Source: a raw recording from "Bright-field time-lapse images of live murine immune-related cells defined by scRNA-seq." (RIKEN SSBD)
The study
Single live mouse cells were filmed in bright field, then isolated by an automated cell picker and profiled by single-cell RNA sequencing, which gave each cell its type. One set covers three cell lines (T cell, leukemia, hematopoietic progenitor), apparently imaged as a mixture (inferred from the file name); another covers primary blood mononuclear cells.

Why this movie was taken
It is one of many single-cell recordings in the collection, made to pair label-free images with a sequencing-based cell type. This cell was typed as the leukemia line. Greyscale transmitted light, Nikon Ti2-E inverted microscope, 20x objective, one focal plane; brightness is optical contrast that depends on focus, not a reporter. 30 frames, 1 min apart, 0 to 29 min. The field is 32 x 32 µm, enlarged 4x (0.08 µm per pixel as shown), with one fixed contrast and no frames dropped or averaged. The crop appears to be re-centred on the cell in each frame (inferred), so travel cannot be read. No treatment, stimulus or control is recorded; medium, temperature and substrate are unknown. The recording was not chosen for any event.

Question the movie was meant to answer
What do the outline, surface and internal texture of this cell look like over 29 min, and do they change?

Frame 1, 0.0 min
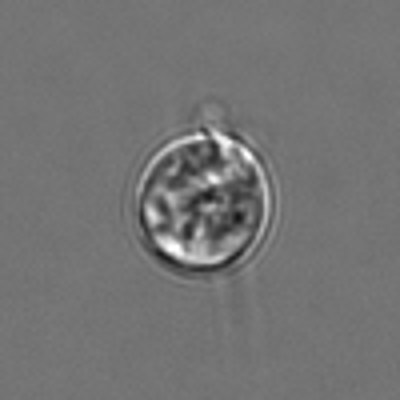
This is a single mouse leukemia-line cell, later typed by its RNA. A tense actin-myosin cortex under the plasma membrane rounds such cells in suspension, while membrane reserves let the surface push out blebs, ruffles or thin protrusions when cortex and membrane locally separate or actin polymerises. In leukemic blasts generally, a large nucleus fills most of the cell, leaving a thin cytoplasm with mitochondria and vesicles that motors and diffusion keep moving. With no stimulus recorded, the movie probes this resting behaviour: how stable the outline is, and how fast the interior rearranges from minute to minute.

At the start the cell is nearly spherical, about 10 µm across, with a smooth, sharply bounded edge, as expected if cortical tension is even and substrate adhesion is weak. The intact outline and well-contrasted interior suggest a living cell, but do not prove it. The mottled interior reflects refractive-index differences among organelles and probably chromatin; no nuclear boundary can be traced, and some bright patches near the edge may be lensing by the round cell.

The clearest break in symmetry is a faint, rounded projection about 2 µm wide at one pole, where the rim is also interrupted. It could be a small bleb, a ruffle tip, or an attached vesicle or debris; whether it grows, retracts or moves around the surface should help distinguish these. From the opposite side, very faint parallel streaks run outward for about 5 µm. They may be out-of-focus filopodia or tethers, so weak local adhesion cannot be excluded.

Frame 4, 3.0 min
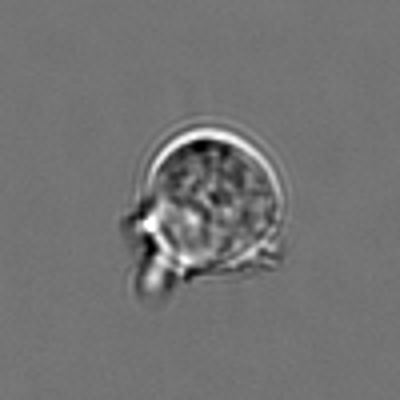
The cell has broken its near-spherical symmetry and is now protruding strongly from one side while the opposite side stays smooth and domed. The faint projection seen at the start was gone within a minute, with only a slight notch in the rim on the other side. By 2 min irregular folds had emerged near that notch, and by 3 min a blunt lobe about 4 µm long and a thin, pleated fringe spread along that half of the surface.

The folded, angular fringe fits actin-driven ruffles better than purely pressure-driven blebs, which tend to be round, although the blunt lobe could be a bleb. Such one-sidedness probably reflects local actin assembly, or a weakened cortex there, with tension maintained elsewhere. The body has not visibly shrunk, and the folds are confined to one side, so apoptotic blebbing is not the favoured reading.

The internal pattern is hardly traceable between minutes, so organelles moved, the cell rolled, or focus shifted; rolling could also bring existing folds into view.

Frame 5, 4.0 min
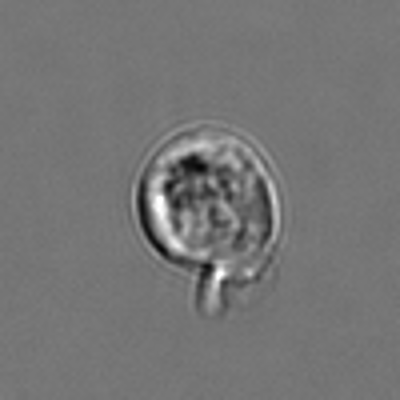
The cell has drawn its protrusive activity into one place: most of the folded fringe has disappeared within a minute, leaving a single straight-sided stalk about 4 µm long and 2 µm wide, with a low, irregular swelling beside it. The rest of the outline is smooth and round again, which suggests that excess membrane was taken back and cortical tension restored there.

The stalk may be the earlier blunt lobe, similar in length but now about half a right angle further round the cell. A simple roll in the plane would have carried the remaining fringe the same way, and it did not move like that, so the surface probably remodelled; tilting out of the plane remains possible. Parallel sides and a narrow base fit an actin-supported extension or uropod-like tail better than a round bleb, but without net travel a tail cannot be established.

The body keeps roughly its size and shows no fragmentation, so this still looks like reversible surface remodelling. The changed interior could reflect rotation or focus.

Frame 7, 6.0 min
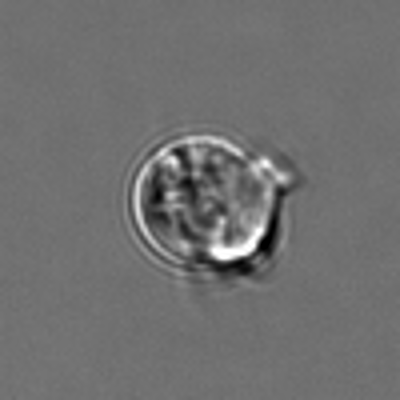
The cell keeps protruding from a limited part of its surface, but that active part now faces a new direction each minute. By 5 min the stalk was gone, leaving at most a bright dot on the rim, and a pleated fringe about 8 µm wide and 4 µm high stood on roughly the opposite side. By 6 min that side is smooth again, and a blunt knob about 2-3 µm long and a low, uneven skirt occupy another sector.

Either actin sheets assemble and collapse within a minute, or a persistent protrusive pole is carried around as the cell tumbles. The interior changes wholesale at each step and shows no turn that would match the moving pole, which speaks against a simple roll in the plane. Tumbling out of the plane, cytoplasmic rearrangement or a focus change could each scramble it. The protrusions also change form, so remodelling certainly contributes, while the share of tumbling stays open.

The body stays round and about 11 µm across, without fragmentation. The strong bright-dark edge beside the skirt is probably partly refraction from a tilted or thick margin.

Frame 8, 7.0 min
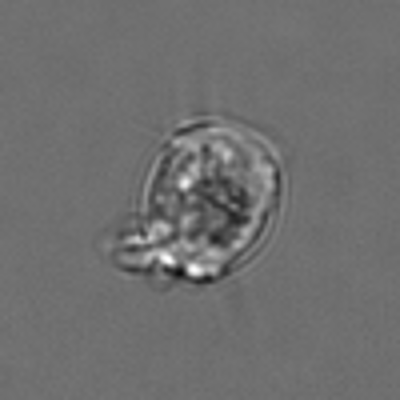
The cell has again put its protrusive activity on a new side, and the body itself is now less round. The knob seen at 6 min is gone and its sector has a fairly smooth edge. Roughly opposite, a blunt projection about 3-4 µm long and 3 µm wide stands out, and the neighbouring margin is bumpy and flattened. The two parallel ridges along the projection suggest a folded membrane sheet or two adjacent processes, probably actin-supported, rather than a simple round bleb.

Rolling in the plane cannot explain this alone: the rough margin now lies on the other side of the main projection from where the skirt lay beside the knob. The cell must have flipped out of plane, rebuilt its protrusions, or both.

The body is slightly egg-shaped, about 11 by 13 µm, which could reflect uneven cortical tension or another viewing angle. The softer rim suggests a focus change, so the altered interior cannot be read as organelle movement. The body remains in one piece.

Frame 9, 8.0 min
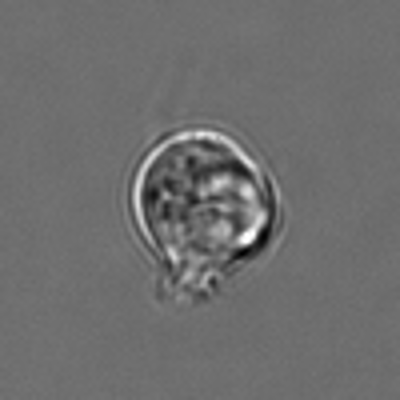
The cell keeps one active pole, and the same neighbourhood may persist across a minute. The two-ridged projection has given way to a ragged, folded tuft about 5 µm wide and 3 µm long, roughly 50° further round. The strong bright-dark margin beside it lies on the same side as the bumpy margin did at 7 min and has shifted in the same sense. Unlike at the previous step, the order of these surface features would fit an in-plane roll, but the interior does not turn with them, so collapse and regrowth nearby is as likely.

Rolling alone would not account for the shape change in any case: the membrane folds probably also remodelled, with actin sheets buckling or partly retracting. The body tapers into the tuft and is otherwise rounder, about 11 µm across, with a smooth dome opposite. This would fit a tense cortex gathering surplus membrane at one pole, as in a uropod, but polarised migration is not shown. The brighter rim suggests another focus change, so the interior again reveals little about organelle movement.

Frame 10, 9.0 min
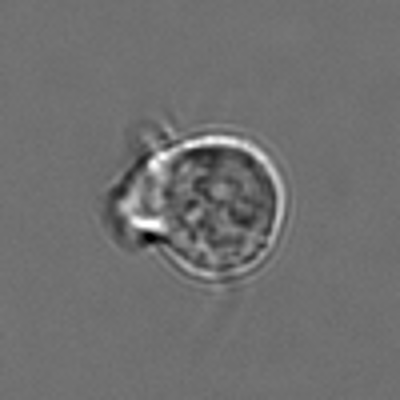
The cell has turned its ragged tuft into a broad, wedge-shaped extension, about 4-5 µm long and 7 µm wide at its base, so cytoplasm as well as surplus membrane probably now enters the active pole. Its few coarse patches contrast with the mottled, rounded body, as expected if the nucleus and most organelles stay behind, though no nuclear boundary confirms this. Actin assembly beneath a broad margin could build such a wedge; contraction of the cortex around the body could also push cytoplasm into it.

The strong bright-dark edge and a pair of faint, thin processes, possibly what remains of the tuft, keep the same order around the rim, both displaced by roughly 120-130°. A lasting pole carried by an in-plane roll would do this, but the body's mottled pattern shows no matching turn, and the stretch between the features was not a wedge before. Remodelling is therefore certain and the roll is not. The rest of the body is smooth and round, with no fragmentation. The pole could be a leading edge or a uropod; without net travel, its direction stays undecided.

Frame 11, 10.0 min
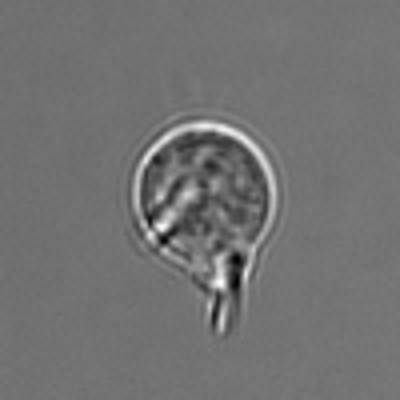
The cell has drawn its broad wedge into a narrow tail while keeping one active pole. The pole tapers from a base about 4 µm wide and now reaches 6 µm from the body, ending in two closely parallel strands. These could be a folded membrane sheet or two adjacent processes. Actin bundling could extend such a tail, and actomyosin contraction around its neck could narrow it.

The wedge, the bright-dark edge beside it and the site of the thin processes keep their order around the rim, all displaced by about 90°. This agreement of three surface features favours a lasting pole carried round with local remodelling on top, but the interior does not clearly turn by the same amount, so an in-plane roll of the whole cell is not established. A bright-dark spot now marks the processes' site, with streaks running inward over the body, so they may have folded over the surface.

The rest of the outline stays round, about 11 µm across, and intact. The shape resembles the "hand-mirror" form described in some leukemic blasts (PMC10632061). It could be a uropod-like tail, but the cell has stayed within about 2 µm of its starting place, so migration is not shown.

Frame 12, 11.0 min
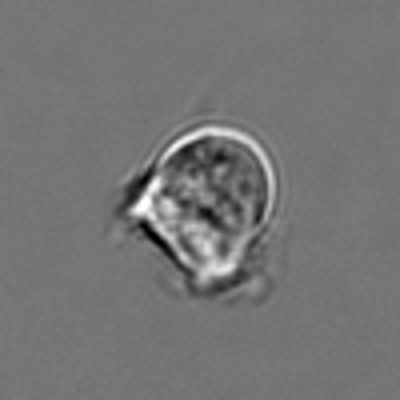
The cell has lost its narrow tail and reshaped the active pole into a broad taper with two corners. One corner lies near the former tail base and ends bluntly, with a faint skirt reaching about 2 µm beyond it. The other is a sharp point near the bright-dark spot of 10 min, where surface that had seemed folded over the body may now be pulled outward. Both sites stay in order with little net roll, so this step shows mainly remodelling of a lasting pole.

The tail probably retracted or spread into the skirt, although tilting out of focus could also hide it. The nearly straight, 6 µm margin between the corners suggests surface under tension, perhaps from an actomyosin bundle or weak attachments at the corners; neither is visible. The opposite dome stays smooth and intact. Loss of the tail within a minute makes the "hand-mirror" shape transient here and weakens the case for a stable uropod.

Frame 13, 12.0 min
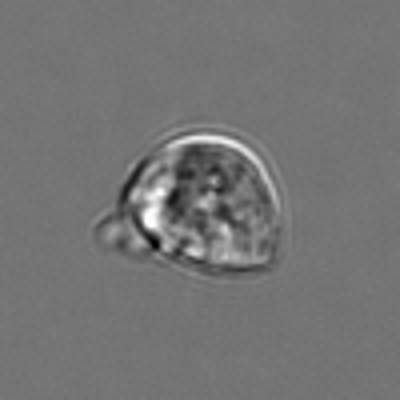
The cell has drawn in much of its two-cornered taper and spread into a dome with one flattened side, while a low-contrast, rounded lobe about 3-4 µm across now bulges next to where the sharp corner was. The lobe's smooth outline and pale contents suit a bleb, in which pressure pushes membrane off a weakened cortex. An actin-supported fold remains possible, and one frame a minute is too slow to show whether it inflates as blebs do.

The blunt corner has lost its skirt, but a corner still ends the flattened side, now about 9 µm long. The order of lobe, flat margin and corner is kept, so the active side probably persists, with remodelling and perhaps a modest roll. The dark arc and bright patches inside the lobe's base suggest overlapping folds or a thick margin, though refraction could exaggerate them. The longer flat side makes a fixed contractile bundle between the corners less likely; spreading against the substrate cannot be judged from this view. The opposite dome is smooth and intact.

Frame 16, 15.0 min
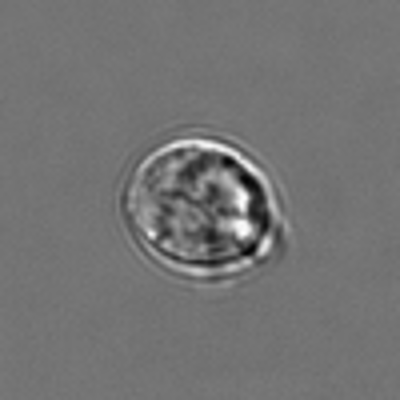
The cell has thrown out a thin, broad sheet from one side and then taken most of it back. By 13 min the body opened through a ragged, folded neck into a faint fan about 11 µm wide with a smooth, arched edge. Its thinness and breadth fit a lamellipodium, probably driven by branched actin, better than a bleb. A minute later only a folded tuft and one straight process remained, and by 15 min only a small flap about 2 µm long.

All three forms occupy nearly the same sector, so the loss is mostly local retraction rather than in-plane rolling, although tilting could hide part of it. Whether the fan grew from the blunt corner of 12 min or the lobe was carried there by a roll is unclear.

The dark arc and bright patches now just inside this margin may be membrane folded back against the body, exaggerated by refraction. Such a fan makes a leading-edge-like pole more plausible than the uropod I favoured at 10 min. The rest stays smooth, oval and intact.

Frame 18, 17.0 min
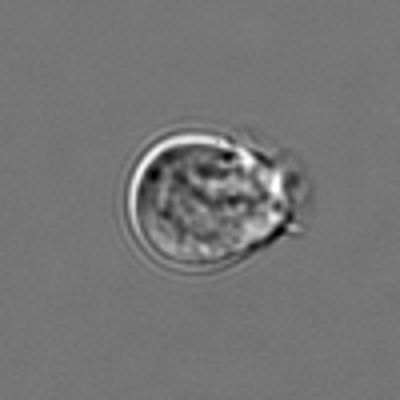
The cell re-extended its active pole, then replaced the extension with a broad taper of the body. From the small flap of 15 min, by 16 min it had put out a straight, ridged process about 5 µm long beside a crumpled tuft. By 17 min that process was gone, leaving a short spike and a faint, rounded lobe about 2 µm high on a body tapered to about 13 by 10.5 µm.

The active site stayed in the same broad sector, shifting by a few tens of degrees and partly back, so a lasting pole that remodels remains the best reading. Actin bundling or folding of a sheet could form the ridged process, while cortical contraction probably pushes cytoplasm into the taper. The pale lobe could be a thin sheet or a bleb.

The dark arc and bright patches vanished by 16 min, as if folds unfurled, but the softer rim then also suggests a focus change. The pale band around a darker centre therefore does not securely mark the nucleus. The opposite dome remains smooth and intact.

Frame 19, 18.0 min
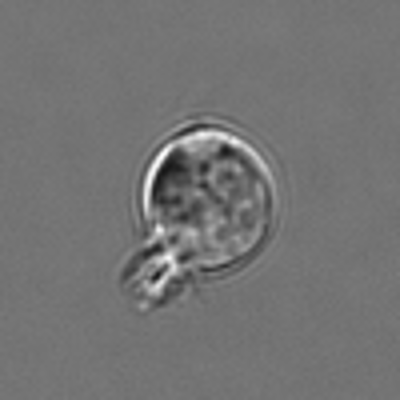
The cell has rounded up its body and now carries its active pole as a distinct appendage, about 5 µm long and wide, set off by a 4 µm neck. The taper of 17 min is gone and the body is about 10.5-11.5 µm across. Its cytoplasm was probably drawn back or partly squeezed into the appendage as cortical tension rose around the neck.

The appendage has a ridged core enclosing a slit, flanked by fainter, rounded margins. This suggests a thin sheet folded or pleated along its axis, perhaps stiffened by actin. Side-by-side blebs are possible but explain the straight core less well.

The pole faces about 110-120° away from its 17 min direction, and its former sector is now smooth. An in-plane roll carrying a lasting pole remains plausible, but neither the spike nor the pale lobe can be matched to confirm it; collapse and regrowth would look similar. The interior changed too completely to track organelles, and the body remains intact.

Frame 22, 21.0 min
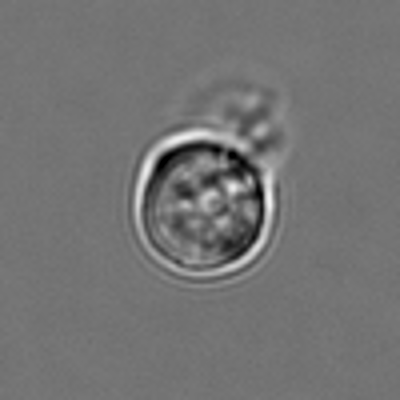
The cell gathered its active pole into a taper, rounded up again, then pushed out a broad, lobed appendage and began to move. By 19 min the body had become a teardrop about 15 µm long, with a narrow tip and a bright fold running inward, as if cytoplasm had flowed back into the taper while membrane pleated along it. A minute later the taper was gone and only a ragged tuft 3-4 µm long remained on an 11 µm round body. Cortical contraction probably drove that rounding.

By 21 min a patchy process with a fainter, curved skirt extends about 5-6 µm. It could be a thin actin sheet or clustered blebs; its blur suggests that it tilts out of the focal plane, so its outline cannot decide. Against the fixed faint background, the body has shifted about 2.5-3 µm in this minute, obliquely to the appendage. Until now it had stayed within about 2 µm of its start.

The pole moved the same way round at each step, by roughly 25°, 70° and 90°, but the interior did not turn with it, so new protrusion beside the old fits at least as well as rolling. A faint streak off the opposite dome at 19 min may be a second, out-of-focus process. The body remains intact.

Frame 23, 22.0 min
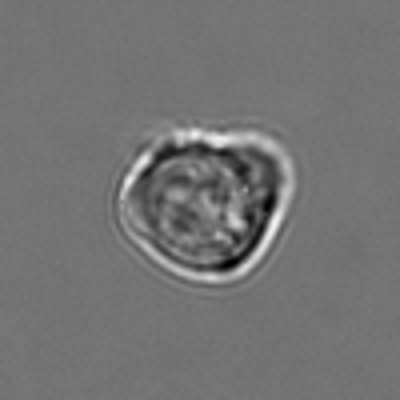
The cell has taken its appendage back into a broader body while moving. Two blunt corners now replace the round outline, and the projected size has grown from about 11.5 to 14 by 12 µm. The wider corner lies near the appendage's former sector, as if the process had shortened and widened while cytoplasm flowed into its base; tilting of the appendage over the body could also contribute. The uneven, beaded margin beside it, about 4-5 µm long, probably holds leftover membrane folds.

Against the fixed faint background, the body advanced about 3 µm in this minute, roughly toward the beaded margin and the side of the former appendage. That would fit an appendage acting as a leading edge, but passive drift cannot be excluded.

A rounded inner contour about 8 µm across is now partly traceable. It stays round where the outer edge bulges into corners, so it is less likely to be just a diffraction fringe and is plausibly the nucleus. The wider corner outside it holds dark patches and small bright dots, probably organelles, while the opposite corner is paler and more uniform. This suggests that cytoplasm deforms around a stiffer nucleus. That second corner shows that deformation is not confined to one pole, but the cell remains intact.

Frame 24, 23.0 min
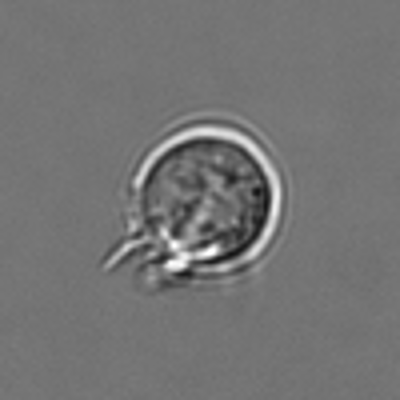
The cell has rounded up again and gathered its surplus membrane at one pole. Both blunt corners are gone, and the body is a near-circle about 11.5 µm across. Cortical contraction probably drew the cytoplasm out of the corners, so the smaller projection need not mean lost volume.

At the active pole, a thin, gently curved process about 4 µm long stands free beside bright, overlapping ridges and a faint, low skirt. The process may be an actin bundle or a sheet seen edge-on, while the ridges suggest membrane pleated against the body as the surface area it had to cover fell.

The body moved another 2 µm, making about 8 µm in one general direction since 20 min. The process and ridges lie toward the flank and rear of that path, so they could be trailing membrane, although drift could also have carried the cell.

The pole now lies closer to the second, paler corner of 22 min than to the beaded margin. It could have formed near that corner, or the beaded margin could have been carried there by a roll of about 130°. The inner contour is no longer traceable, so its identification as the nucleus stays unconfirmed. The remaining surface is smooth and unfragmented.

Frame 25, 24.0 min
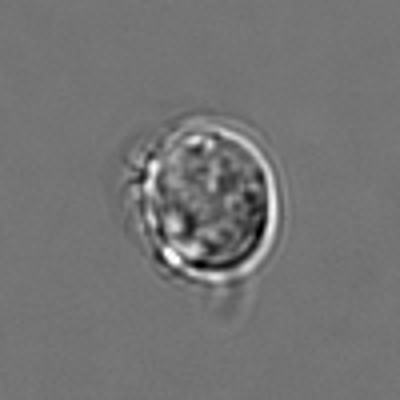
The cell has withdrawn or folded away its free process and spread its surplus membrane along one flank. A beaded margin about 8 µm long now carries only a low tuft of fine spikes, 1-2 µm high, probably small ruffles or collapsed folds. The body has become an oval of about 11 by 13 µm, which could reflect relaxed cortical tension there or a tilted view. Its displacement has almost stopped, with less than 1 µm in this minute.

A very faint, smooth lobe, about 4 µm long and wide, now extends roughly 120° round from the tuft. Its pale contents suit a bleb or thin actin sheet, possibly out of focus, so protrusion may no longer be confined to one compact pole. The lobe lies on the side the cell had been moving away from, so retracting rear membrane is a further possibility.

The bright fold at the former process base and a dark granule near the opposite rim have close counterparts in their earlier positions. If these are the same structures, there was little in-plane roll and local remodelling dominated, though the rest of the mottled interior cannot be matched. Bright patches with dark shadows inside the flank could be overlying folds or vesicles. The body remains intact.

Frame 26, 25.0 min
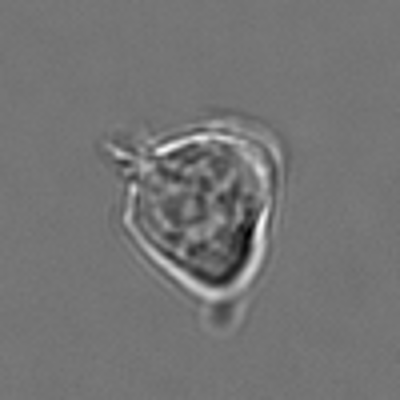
The cell is now shaped by two protrusive sites at once. Its body has tapered toward the pale lobe, which shortened from about 4 to 3 µm, while body plus lobe kept a similar reach. Cytoplasm therefore probably advanced into the lobe's base, driven by cortical contraction elsewhere or pulled by a lobe that grips the substrate; neither force is visible. The lobe's darker centre could mean more content or better focus, and bleb and actin sheet remain possible.

At the other site, the beaded flank has resolved into a narrow process 3-4 µm long, with closely parallel strands and a gap in the rim at its base. Surplus membrane was probably gathered or folded there, perhaps supported by actin, leaving straighter edges and a blunt corner that suggest surface tension.

Both sites roughly keep their places, so remodelling outweighs in-plane roll here, and a single lasting pole no longer describes the cell. A faint contour outside the far shoulder could be a thin skirt or a tilted margin. The body remains intact.

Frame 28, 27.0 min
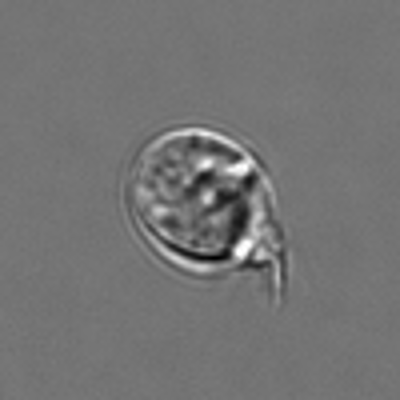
The cell shifted its main protrusion to a new side, then collapsed it into a narrow tail. By 26 min the stranded process was gone, and a broad lobe about 5 µm long and 7-8 µm wide stood about 130° round from it, beside a rounded body. The pale lobe kept its size and direction, so a whole-cell roll is unlikely to explain this; the process probably retracted or tilted away. The broad lobe lies near the faint shoulder contour of 25 min, which may have been its early margin or the same sheet seen at another tilt. Its fine, patchy contents suggest that cytoplasm entered it while the nucleus probably stayed in the body. The body also shifted about 2.5 µm in that minute, toward the side between the two lobes, so protrusion there may have pulled it, though drift is possible.

By 27 min a triangular base and a thin tail about 4 µm long lie some 50° further round, and the pale lobe has disappeared. Actomyosin contraction could have returned cytoplasm to the now oval body and pleated the surplus membrane. The bright patches with dark shadows near the base fit overlying folds, though refraction exaggerates them. The tail resembles that of 10 min, so this shape recurs without being stable.

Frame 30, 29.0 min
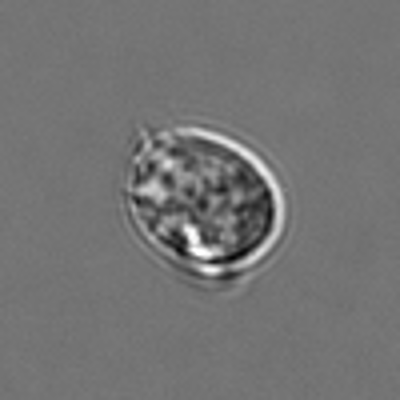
The cell opened several protrusive sites, then drew nearly all of them in. By 28 min the thin tail had become a wedge about 3-4 µm long. A smooth round lobe 2 µm wide, the clearest bleb candidate so far, stood beside it, with a faint 3 µm lobe roughly opposite. A blurred streak off the flank may be another, out-of-focus process.

By 29 min only a 1-2 µm spiky tuft and a low pale swelling remain on a smooth oval, about 10.5 by 13 µm. The opposite lobe's site, the wedge's site and its bright base patches can all be matched after one turn of about 45-50°. However, neither the mottled interior nor the long axis of the oval turns with them, so an in-plane roll is not established; retraction with the remnants reshaped in place would look similar. The bright patches probably mark membrane folded against the body, exaggerated by refraction.

Over 29 min the outline was remodelled within minutes without fragmentation or sustained shrinkage, fitting repeated actin-driven protrusion and cortical contraction. The cell ends about 6 µm from where it started, after one excursion and a partial return. Neither a lasting polarity nor organelle motion can be established.

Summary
A leukemia-line cell in suspension is probably rounded by a tense actomyosin cortex, while folded membrane reserves let it protrude without much stretching. This cell repeatedly extended and recovered its surface. It began nearly spherical with one faint projection (0 min), then formed folds and a lobe (3 min), a stalk (4 min) and a ragged tuft on a tapered body (8 min). A wedge narrowed into a tail (9-10 min), and a fan about 11 µm wide opened at 13 min but was mostly gone by 15 min. Branched actin probably drove the fan, and cortical contraction the rounding that followed. For 20 min the cell stayed within about 2 µm of its start; it then shifted about 8 µm between 20 and 23 min, while an appendage was taken into a cornered body (22 min) that rounded up again (23 min). From 24 min protrusions occupied more than one side, before shrinking to a small spiky tuft and low swelling on a smooth oval at 29 min. Remodelling clearly moved the protrusive sites. Rolling may have helped, but the interior never turned convincingly with them, and neither actin nor myosin was imaged.

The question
The movie answers this partly. The outline changes clearly: the body alternates between round (0, 23 min), tapered (8, 19 min), cornered (22 min) and oval (15, 29 min). The surface is usually smooth over much of the body, with folds, tufts, sheets or lobes elsewhere, often changing within a minute (3-4, 13-15, 26-27 min). The interior stays mottled but its pattern is barely recognisable from one minute to the next. Tumbling, focus and overlying folds prevent this from being read as organelle movement, and only at 22 min is a probable nucleus partly outlined. The cell stays intact, without sustained shrinkage. A fixed faint background lets displacement be measured despite the re-centred crop, but drift cannot be separated from migration, and one focal plane with one-minute sampling leaves bleb dynamics and lasting polarity unresolved. A single cell cannot define its type: of three other leukemia-line cells viewed, one stays nearly spherical, while two protrude strongly.

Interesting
1. Faint streaks about 5 µm long extend from the cell in several frames. In the first 10 min they keep nearly one axis while the protrusions move around: they lie opposite the projection at 0 min, on the folded side at 2 min and on two sides at 7 min. Later they are rarer and point elsewhere (11, 19, 28 min). They could be out-of-focus filopodia or fibres tethering the cell before it moved. Confidence is low, since optical or flow effects are possible. A membrane dye with fast z-stacks and adhesion imaging would test this.

2. Tails, fans and rounded bodies recur rather than follow one sequence. The cortex may switch between actin-driven protrusion and contraction using a shared membrane reserve; in T cells, lowering Arp3 replaces lamellipodia with blebs (PMC7028084). Recurrence is fairly certain; the mechanism here is a guess. Actin and myosin reporters at intervals of a few seconds, with Arp2/3 or myosin inhibition, could separate the two.

3. At 22 min a contour about 8 µm across stays round inside a cornered outline, suggesting a stiff nucleus within deformable cytoplasm. Confidence is moderate at best, because it is clear in only one frame. A live DNA dye would identify it, and squeezing cells through constrictions would test its stiffness.

